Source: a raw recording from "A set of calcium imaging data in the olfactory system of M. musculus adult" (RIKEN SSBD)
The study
In vivo two-photon GCaMP imaging of the adult mouse olfactory system, from sensory neurons to mitral/tufted cells, comparing activity during nasal airflow and during odors at several dilutions.

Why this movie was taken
It is one trial of a concentration series (butyric acid and 'Hex', 1:300 and 1:100, plus a no-odor blank). Here the odor is butyric acid 1:100 (inferred from the file label). The mouse is tracheotomized, with artificial sniffing, one cycle per 0.6 s (inferred). GCaMP3, whose fluorescence rises with calcium, is in mitral/tufted cells, probably dendrites in glomeruli (inferred). Both panels show the same 509 x 24 µm strip, 0.66 µm per displayed pixel. Top: fluorescence, fixed contrast. Bottom: dF/F against the mean of 48-53 s: black no change, red +30%, yellow +80%, white +150% or more, blue -25%, cyan -50%. 207 frames, 0.106 s apart, each the mean of 3 scans, cover 48.0-69.8 s of a 73 s recording. Odor onset is not recorded; about 55 s is inferred; offset is unknown. Smoothed; no motion or bleaching correction, so shifts or drift may appear as dF/F changes.

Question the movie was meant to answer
Does mitral/tufted calcium change around odor delivery and, if so, where along the strip, when, and in which direction?

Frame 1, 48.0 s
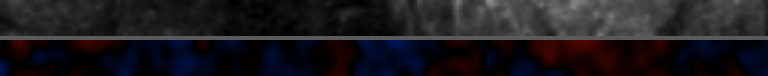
Mitral and tufted cells are the output neurons of the olfactory bulb. Each usually sends one apical dendrite into a glomerulus, where axons of sensory neurons sharing one odorant receptor release glutamate onto its tuft. Periglomerular and short-axon cells inhibit this input stage, and granule cells inhibit the lateral dendrites, so an odor can raise calcium in some glomeruli and lower it in others. Sensory neurons also respond to airflow itself, so artificial sniffing probably supplies a rhythmic drive even without odor. Butyric acid at 1:100 will test how odor input adds to or suppresses that background.

For now the network is at its pre-odor baseline. GCaMP3 is strongest in a patch of dense neuropil roughly 100 µm wide, about the size of a glomerulus, bordered by a darker gap on one side and by thin, fibre-like processes, probably dendrites, on the other; the long dim stretch beyond holds little labelled neuropil or lies partly out of focus. Calcium in the dense patch sits slightly above its own baseline mean, while small, weak rises and dips are scattered elsewhere. The patch's coherence could reflect spontaneous or sniff-driven activity, but a single frame cannot separate this from slight movement, nor tell whether the dim stretch's fluctuations are more than noise.

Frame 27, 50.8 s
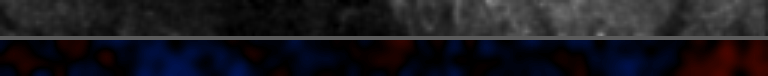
The mitral/tufted network stays at its pre-odor baseline, but its small calcium swings already follow the artificial sniff. The dense patch rises and dips by about 5% every 0.6 s, with dips at 48.4, 49.0, 49.6 and 50.2 s. The neuropil across the dark gap swings about as much in nearly the opposite phase, low at 49.4 s and high again now. The fibre-like processes and parts of the dim stretch share the period, peaking slightly later than the patch.

If this is neural, the dark gap probably separates two glomeruli whose dendrites receive airflow-driven input at different phases of the sniff; in other work, olfactory bulb calcium signals also lock to the sniff without added odor, with preferred phases that differ between glomeruli (PMC7378796). GCaMP3 blunts a 0.6 s rhythm but evidently does not erase it. Small focus shifts caused by the pulsed airflow could produce a similar cycle. An odor response should therefore be larger, last longer and respect glomerular borders.

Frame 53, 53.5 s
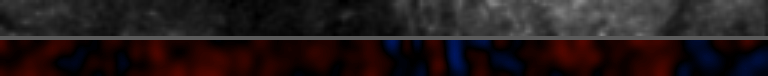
The mitral/tufted network is still at its pre-odor baseline, and its swings keep following the sniff. Calcium in the dense patch dips near 50.9, 51.4, 52.0, 52.7 and 53.3 s and rises between, one cycle per 0.6 s, while the neuropil across the dark gap does the opposite. The whole patch moves with one sign and nearly one phase, and the sign flips sharply at the gap. This strengthens the idea of two glomeruli driven out of phase by airflow: sideways displacement would alter mainly the edges, and the neighbouring fibres stay in place to within a fraction of a micrometre. Movement in depth at the sniff rate is still possible.

One thin, probably dendritic process falls by about 5-10% by 53.1 s and stays dim, with milder dips in the neuropil beside it. A slow drop in its activity or a slight displacement would both fit. The far end of the dim stretch sinks a little around 52.2 s, and the part nearer the fibres rises to about 7% at 53.0 s; parts of the stretch share the sniff rhythm, so they hold labelled neuropil.

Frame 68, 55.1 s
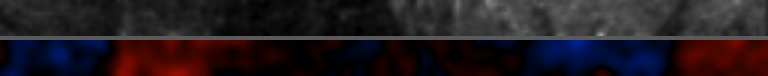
Mitral/tufted dendrites in part of the dim stretch may be starting to respond. At 55.1 s a segment about 65 µm long, roughly glomerular in size, rises by about 10%, up to 20% in places, with a sharp edge against neuropil that is dipping. Until now the segment has only followed the sniff, within about 7% of its mean and last low at 55.0 s, so this is its largest rise yet. The timing matches the inferred odor onset, so sensory axons carrying butyric acid input may be exciting this glomerulus, but the rise must grow or last to count as an odor response.

Elsewhere the network behaves as at baseline. The dense patch dips at 53.8, 54.3 and 55.0 s, one sniff cycle apart, as neuropil across the gap rises; that opposing rise has grown slightly, to about 13% at 55.0 s. A small process beyond the fibres flared at 54.0-54.1 s and mostly faded by 54.6 s: either a brief dendritic transient or a passage through focus.

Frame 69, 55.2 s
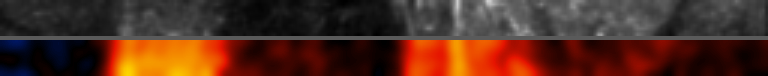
Butyric acid is now very probably exciting mitral/tufted dendrites in at least two separate territories. The segment that began rising at 55.1 s jumps from about 10% to 55-60%, up to about 75% in places, across some 75 µm. About 0.1 s behind its first rise, the fibre-like processes go from baseline to about 35-40%, with about 60% along one bright process. This is far above the earlier swings, and both areas brighten in the raw fluorescence without a matching loss beside them, so movement alone is unlikely.

Sensory axons carrying two receptor types probably release glutamate onto these tufts within the same sniff, the first slightly earlier or more strongly. The sharp edges suggest two glomeruli, so the fibres are probably a territory of their own, and this part of the dim stretch holds more labelled neuropil than I first suggested. The dense patch climbs in this same frame from a sniff trough of about -6% to about 10%, above its earlier peaks, so it may be joining too. The neuropil across the gap falls back meanwhile, as its opposite sniff phase predicts. Persistence remains to be tested.

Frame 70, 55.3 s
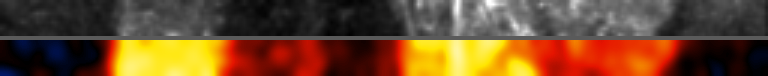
Butyric acid clearly recruits the dense patch as a third territory. Its mitral/tufted calcium jumps from about 10% to 35-40% in 0.1 s, up to 50% in places, and its neuropil brightens in the raw fluorescence too. Calcium keeps climbing in the first segment, to about 90%, and in the fibres, to roughly 75-80%, with about 115% along the same bright process.

The three onsets are almost simultaneous. The segment shows the first excess, at 55.1 s, but the fibres and the dense patch both leave baseline at 55.2 s, and all three pass half of their first rise within about 0.05 s, less than one frame. One inhalation therefore probably delivers odor to all three receptor types, and the patch's smaller rise may mean less sensitive receptors, although its high resting fluorescence also lowers its dF/F. The neuropil across the dark gap falls back near baseline, so the gap looks like a functional glomerular border, and tissue-wide movement is a poor explanation. The milder rise beside the first segment may be out-of-focus dendrites or scattered light.

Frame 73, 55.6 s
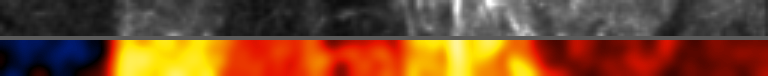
The response to butyric acid begins to show the sniff rhythm. Mitral/tufted calcium peaks near 55.4 s in all three territories, then sags together: by 55.6 s the first segment falls from about 102% to 84%, the fibres from about 90% to 75%, and the dense patch from about 38% to 18%. Excitation thus weakens between inhalations everywhere, most steeply in the patch, where weaker input or periglomerular inhibition may end each burst sooner. A fall over 0.2 s does not exceed the indicator: in vitro values imply a half-decay near 0.13 s for GCaMP3 at 37 °C (calculated from PMC4630588), so movement need not be invoked. The neuropil across the gap rises to about 15%, again opposite to the patch.

The dim neuropil between segment and fibres climbs to about 35%, last in the part nearest the fibres, which reaches half of this first rise about 0.3-0.4 s after the main territories. Because it rises while its neighbours sag, scattered light cannot be the main cause; later-recruited dendrites fit better. Beyond the segment a weak dip persists, too small to call inhibition.

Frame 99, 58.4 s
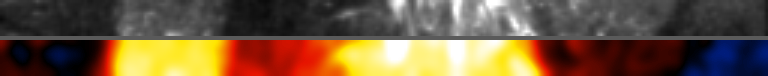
Butyric acid now drives sustained, sniff-paced excitation in two territories, while other mitral/tufted neuropil responds more briefly. Calcium in the first segment and the fibres dips and recovers every 0.6 s, between about 60-85% and 100-110% in the segment and 75-95% and 120-125% in the fibres, so each inhalation renews the receptor input. A process at the fibres' edge climbs over about 1.7 s to above 150% at 57.0 s and stays bright with only a small ripple: probably a late-recruited dendrite with slow calcium build-up. The dim neuropil between them peaks on two sniffs, at 56.3 and 56.9 s, then falls to about 20% beside the segment but stays near 100% beside the fibres, so their responding territory is wider than it first seemed.

Neuropil across the dark gap jumps to about 55-60% at 56.1 s, peaks again near 30% at 56.7 s, then sinks about 7% below baseline by 58.4 s. The 1:300 trial repeats this sequence, and both Hex trials show the fall alone, but a no-odor trial does not, so odor-recruited inhibition fits better than focus drift; other studies report odor suppression in about a third of mitral/tufted cells (PMC6597857). The dense patch gives successively smaller peaks, about 30, 24, 16 and 11% at 55.9-57.8 s: adaptation or growing inhibition.

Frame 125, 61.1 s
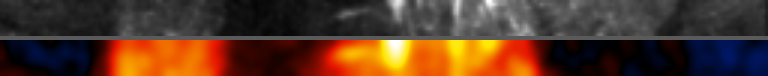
Butyric acid still excites mitral/tufted dendrites in the first segment and the fibres, and calcium there rises and falls in step with every sniff. Troughs come at 58.7, 59.2, 59.9, 60.5 and 61.1 s, 0.6 s apart, with swings of about 60-100% in the segment and 70-118% in the fibres. Each inhalation therefore brings a fresh pulse of receptor input that GCaMP3 only partly smooths. Both the peaks and the troughs drift slowly down, as receptor adaptation or growing inhibition would produce. The trough at 61.1 s, about 49% in the segment and 55% in the fibres, is the deepest so far and could mark weakening input.

The dim neuropil between them declines to about 5-10% beside the segment, so its response is ending first. The process at the fibres' edge stays near or above 150% at its core. The dense patch averages only a few percent above baseline but still peaks near 10% with each sniff. Neuropil across the gap holds steadily 5-9% below its mean, and its opposing rhythm has almost vanished, which fits sustained inhibition better than drift.

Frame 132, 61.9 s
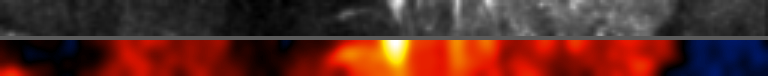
Excitation by butyric acid is now ending in the first segment and the fibres, while other neuropil becomes active. Mitral/tufted calcium in both territories makes one last sniff-timed rise, to about 75-90% at 61.3 s, then falls to about 20% in the segment and 30-40% across most of the fibres by 61.9 s. At a 0.6 s rhythm the next peak was due about now and did not come, so receptor input has dropped, very probably at odor offset. The total of about 6.5 s resembles the response in the 1:300 trial.

The far end of the dim stretch rises to about 14% at 61.5 s, and the dense patch climbs from near baseline to about 25%, its neuropil visibly brighter. Both Hex trials show rises in these two places at the same time, without the preceding strong excitation, but a no-odor trial shows little. This points to an off-response, by release from inhibition or rebound, rather than a focus shift. Neuropil across the gap stays below baseline, again respecting that border. The process at the fibres' edge stays near 150% at its core while its neighbours fade, so its calcium clears more slowly; the same slow process appears in the 1:300 trial.

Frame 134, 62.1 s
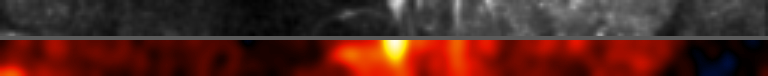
Mitral/tufted calcium in the first segment is now close to baseline, so its response to butyric acid is ending, while the fibres are slower to recover. The segment falls from about 20% to 10% in 0.2 s and no longer stands out from its neighbours. Most of the fibres ease only to about 20-30%, with about 40% along the bright process. The segment's decline fits GCaMP3 decay after receptor input falls, and the sniff peak expected near 61.9 s is missing, which supports odor offset. The fibres may keep some input or simply have further to decay.

The dense patch slips to about 15-20%, still above its level during most of the odor. The far neuropil beyond the segment rises again to about 15%, one sniff after its first rise at 61.5 s, and the dip across the dark gap shrinks. Waning lateral inhibition could explain all three, with each sniff now exciting dendrites that the odor had held down. The curved process beside the fibres stays distinct because its calcium fades more slowly than the background.

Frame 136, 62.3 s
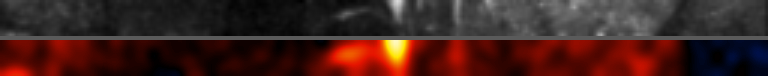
The fibres' mitral/tufted dendrites now follow the first segment toward baseline, so excitation by butyric acid is ending in both main territories, the fibres last. Calcium between the fibres drops from about 20-30% to 10-15% in 0.2 s, while the brightest process keeps about 20%. The segment stays low with no sniff-timed rebound, which supports odor offset. The fibres therefore receive little lasting extra input, and their fall is no steeper than the falls between sniffs during the odor, so indicator decay can account for it.

The process at the fibres' edge is still above 100% at its core, and the curved one beside it holds about 30-50%; both are declining, more slowly than their neighbours, as slow dendritic calcium would. The dense patch dips only to about 10% at 62.2 s before rising again, so its average stays raised as sniff-timed pulses ride on it. The far neuropil peaks near 19% at 62.2 s. Both keep the off-response explanation alive, while neuropil across the dark gap stays only slightly below baseline.

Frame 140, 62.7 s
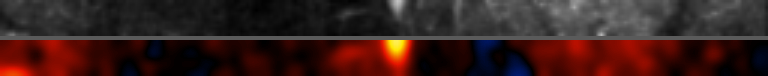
Excitation by butyric acid is essentially over in both main mitral/tufted territories, while the dense patch remains more active than before the odor. The first segment stays near baseline for a full sniff after its fall, which supports odor offset. The brightest process among the fibres loses most of its last 20%, and neuropil between the fibres and the dense patch dips weakly below baseline from 62.6 s. Lingering granule-cell or periglomerular inhibition, or reduced resting drive, could cause that undershoot, though displacement must still be ruled out.

The dense patch rises to about 27% by 62.5 s, then falls to about 15% by 62.7 s, while neuropil across the gap recovers. This repeats the rise at 62.0 s one sniff later. The patch therefore shows both an off-response, its raised average, and a sniff rhythm riding on it: airflow may be driving this glomerulus more strongly as odor-recruited inhibition wanes. The far neuropil pulses again to about 14%. The curved process fades to about 15-20%, and the process at the fibres' edge continues its slow decline, now near 100% at its core.

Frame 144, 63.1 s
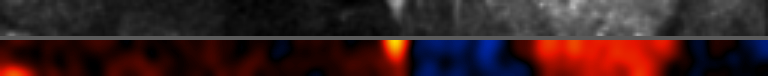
The dense patch becomes active a third time while mitral/tufted calcium between the fibres sinks below baseline. The patch falls to about 8% at 62.8 s, then climbs to about 28% by 63.1 s, filling its neuropil up to both borders. Its peaks near 62.0, 62.5 and 63.1 s are one sniff apart, the same rhythm as before the odor but larger and on a raised average. Airflow could be driving this glomerulus more strongly as inhibition recruited by butyric acid wanes. Sniff-driven focus shifts remain an alternative, although the tissue does not move sideways by more than about 0.1 µm here.

The fibres' undershoot spreads from 62.8 s across most of their territory, to about -5%, lasting through the patch's rise. Their own sniff rhythm has also gone: the roughly 4% pulses seen before the odor are no longer visible. Lingering granule-cell or periglomerular inhibition, or adapted receptor input, would lower both the resting calcium and the airflow response. The neuropil across the gap is back near its mean. The dim stretch, including the first segment, stays near baseline, consistent with odor offset.

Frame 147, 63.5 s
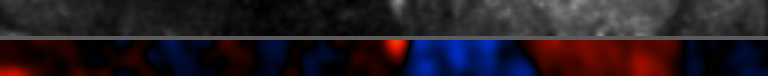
The dense patch falls back from its third rise while the fibres' mitral/tufted calcium keeps sinking below baseline. The patch declines from about 28% to 12-13% over 0.3-0.4 s. This low comes one sniff after the trough at 62.8 s, so it fits airflow-locked input, and GCaMP3 decay can follow a fall of this speed.

The fibres' undershoot deepens to about -10%, and -15% along the brightest process, and does not reverse as the patch falls, so it follows a slower process than the patch's cycle. The same undershoot follows the odor in the 1:300 trial but not a no-odor trial, so lingering granule-cell or periglomerular inhibition, or depressed airflow input, fits better than focus drift. The neuropil across the gap hardly changes as the patch falls, so a simple exchange of signal across that border is unlikely here.

The process at the fibres' edge fades from about 75% to 40% at its core, as slowly clearing calcium would. The dim stretch settles around baseline.

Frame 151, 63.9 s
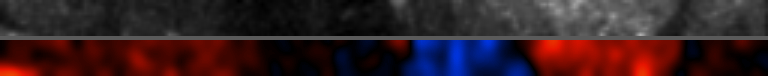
The dense patch completes a fourth rise, so its mitral/tufted neuropil is still following the sniff. It climbs from about 12% to 28% by 63.8 s, then eases to about 20% by 63.9 s. The peaks recur every 0.6-0.7 s at nearly constant height, about 24-28%, so airflow input neither gains nor loses strength over these cycles. The tissue now begins to slide sideways, by about 1 µm at 63.9 s, but this is slow compared with the sniff and does not pace the patch.

The fibres' calcium stays about 10% below baseline, and 20% along the brightest process, throughout. Their undershoot began before the slide and does not follow the patch's cycle, so lingering inhibition or reduced input is likelier than displacement. The process at the fibres' edge is nearly back to baseline, completing its slow decay.

The dim stretch, including the first segment, rises broadly by about 10% from 63.7 s. This is too weak and borderless to mean renewed glomerular excitation, and the neuropil across the gap merely returns toward baseline.

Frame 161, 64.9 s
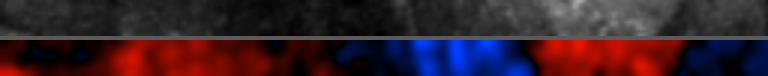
Airflow-related cycling probably continues in the dense patch, while a weak rise in the dim stretch becomes glomerulus-like. The patch's mitral/tufted calcium peaks again near 64.3 s at about 21%, falls to about 6% at 64.6 s and returns to about 21% by 64.9 s. The spacing still fits the sniff, but these peaks are smaller, so its off-response is fading.

In the dim stretch, calcium rises to about 10-18% across some 70 µm, with fairly sharp edges by 64.4 s, so my "borderless" description no longer fits. The area overlaps the first segment, where airflow may again be exciting dendrites after the odor. It weakens and recovers roughly in step with the patch, so both may share the sniff drive.

The fibres sink to about -15%, and to about -23% in narrow, steady bands. These bands lie on the processes that were brightest before the odor and most excited by it, so a loss of their resting calcium fits well. The tissue has slid sideways by about 1.5 µm, but allowing for that slide leaves the deficit almost unchanged, and the 1:300 trial shows the same bands without it. Lingering inhibition or depressed airflow input is therefore likelier than displacement.

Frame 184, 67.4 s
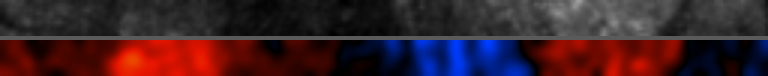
The first segment's mitral/tufted dendrites are probably becoming active again, well after the inferred end of the butyric acid. Calcium there climbs from about 18% to about 25% by 66 s and 28% now, with a core near 37%, and its neuropil brightens against darker surroundings across some 75 µm. The weak rise around it shrinks, so glomerular edges sharpen. Renewed airflow drive, rebound after inhibition or lingering odorant could explain this, though it stays well below the odor peak. Sideways sliding cannot: the tissue moves back by about half over this interval while the segment stays raised. Slow drift in depth remains possible.

The dense patch keeps its sniff rhythm, but on a sinking average: its peaks are about 20% at 65.5 s, 15% at 66.0 s, 13% at 66.7 s and 20% at 67.3 s, with troughs of 0-5%. Its drive after the odor is thus slowly returning toward the pre-odor level.

The fibres hold at about -14%, near -22% along the brightest process, in the same narrow bands while the tissue slides back, so their deficit is not following the displacement. Reduced resting activity remains the better reading.

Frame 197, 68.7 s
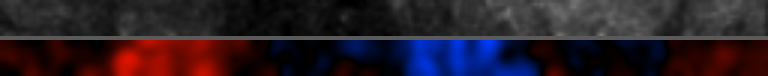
The first segment's late activation levels off, while the dense patch and the neuropil across the dark gap continue to alternate at the sniff rate. Mitral/tufted calcium in the segment stays near 25-29% over about two sniffs, then eases to about 20% at 68.7 s, keeping its glomerular edges. A plateau this steady fits weak, ongoing airflow drive or slow focus drift.

The patch dips near 67.6, 68.1 and 68.7 s, one sniff apart, each time as the neuropil across the gap rises slightly. Its intervening peaks shrink from about 20% to 15% and 11%, so its extra drive after the odor is weakening toward the size of the pre-odor cycle. The opposition across the gap is the same one seen before the odor, which suits two glomeruli driven at opposite sniff phases; sniff-paced movement in depth cannot be excluded.

The tissue has now slid back to its starting position, to within about 0.3 µm, yet the fibres keep the same narrow bands at about -15 to -20%. Sideways displacement is therefore not their cause; a lasting drop in resting calcium fits better.

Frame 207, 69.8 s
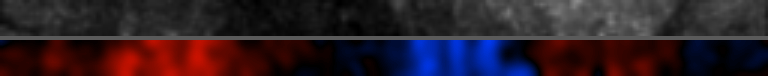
The mitral/tufted network ends with sniff-paced fluctuations much like those before the odor, but two territories have not returned to baseline. The dense patch dips near 68.8 and 69.4 s, one sniff apart, and rises to about 7% at 69.1 s and 13% at 69.6 s before easing, so its airflow rhythm persists. The neuropil across the dark gap again moves roughly oppositely.

The first segment stays raised. It slips to about 15% at 69.0-69.1 s and returns to about 24% at 69.3 s, as dim neuropil around it rises too, so it is still modulated at about the sniff rate. Its late elevation may be airflow-driven or rebound activity, though slow drift in depth is not excluded. The fibres hold at about -11 to -20% in fixed bands, without the sniff rhythm they had before the odor, although the tissue lies where it started. Lasting inhibition or depressed airflow input is therefore likelier than displacement.

The strongest evidence for an odor effect is the sniff-paced excitation of the first segment and fibres from about 55 to 62 s. The dense patch responded briefly and then again after the odor, and the drops in the fibres and across the gap probably reflect real suppression.

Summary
Sensory axons carrying input from single receptor types excite mitral/tufted dendrites in glomeruli, while local interneurons can restrain that excitation. From 48 to 55 s, GCaMP3 showed small swings of about 5% at the 0.6 s sniff period, in opposite phase on the two sides of the dark gap. Calcium then rose almost together in the first segment, the fibres and the dense patch (55.1-55.3 s), consistent with butyric acid driving several glomeruli. The first two territories pulsed with every sniff, at first between about 60-95% and 100-125%, declining slowly until 61.3 s; the patch gave shrinking peaks and was near its baseline by about 58 s. Neuropil across the dark gap reached 55-60% at 56.1 s, then stayed 5-9% below its mean. By 62.7 s excitation in both main territories was essentially over, probably because the odor had ended. The patch and the far neuropil then rose as an off-response, the fibres sank to about -10 to -25% and lost their sniff rhythm, and the segment regained about 15-29%.

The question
The movie, compared with the other trials of the series, answers most of it. Mitral/tufted calcium clearly increases near the inferred odor onset, strongly and persistently in the first segment and fibres from about 55 to 62 s, and briefly in the dense patch and the neuropil across the gap. The frame at 55.3 s shows the rise with sharp, glomerulus-like borders, against weak fluctuations at 48.0 s; by 62.1 s the segment has nearly recovered. The 1:300 trial repeats the pattern at similar strength, and a no-odor trial lacks it, so airflow alone does not explain it. Decreases are probably real: the fibres' deficit at 63.5 and 69.8 s recurs at 1:300, is absent in the no-odor and Hex trials, and outlasts a 1.5 µm sideways slide that came and went between about 63.5 and 68.5 s. The dip across the gap occurs in all four odor trials and not in the blank. Neither shows whether inhibition or reduced input is the cause, and movement in depth was not measured.

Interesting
1. Recruitment has two stages. Three territories reach half of their first rise within about 0.05 s, but the neuropil beside the fibres follows about 0.4 s later and the neuropil across the gap not until about 56 s. Polysynaptic excitation or less sensitive receptors could cause the delay. Confidence is high for the delay, low for the cause. Repeat at several dilutions, with faster imaging and recorded airflow.

2. The fibres lose both resting calcium and their airflow rhythm after the odor: pulses of about 4% before it fall to about 0.5%. Receptor adaptation or lasting inhibition could silence their airflow drive. Confidence is fairly high that it is neural, low for the mechanism. Image sensory terminals in the same glomerulus, block local GABA receptors, and record until recovery.

3. The dense patch peaks near 62.0, 62.5, 63.1 and 63.8 s, at the sniff rate on a raised average. All four odor trials show a rise in the patch around 62 s; the no-odor trial shows much less. Release from odor-driven inhibition may leave this glomerulus more responsive to airflow. Confidence is high for the rhythm, moderate for an off-response. Change the odor duration, pause the artificial sniff, and track a calcium-insensitive structural label.

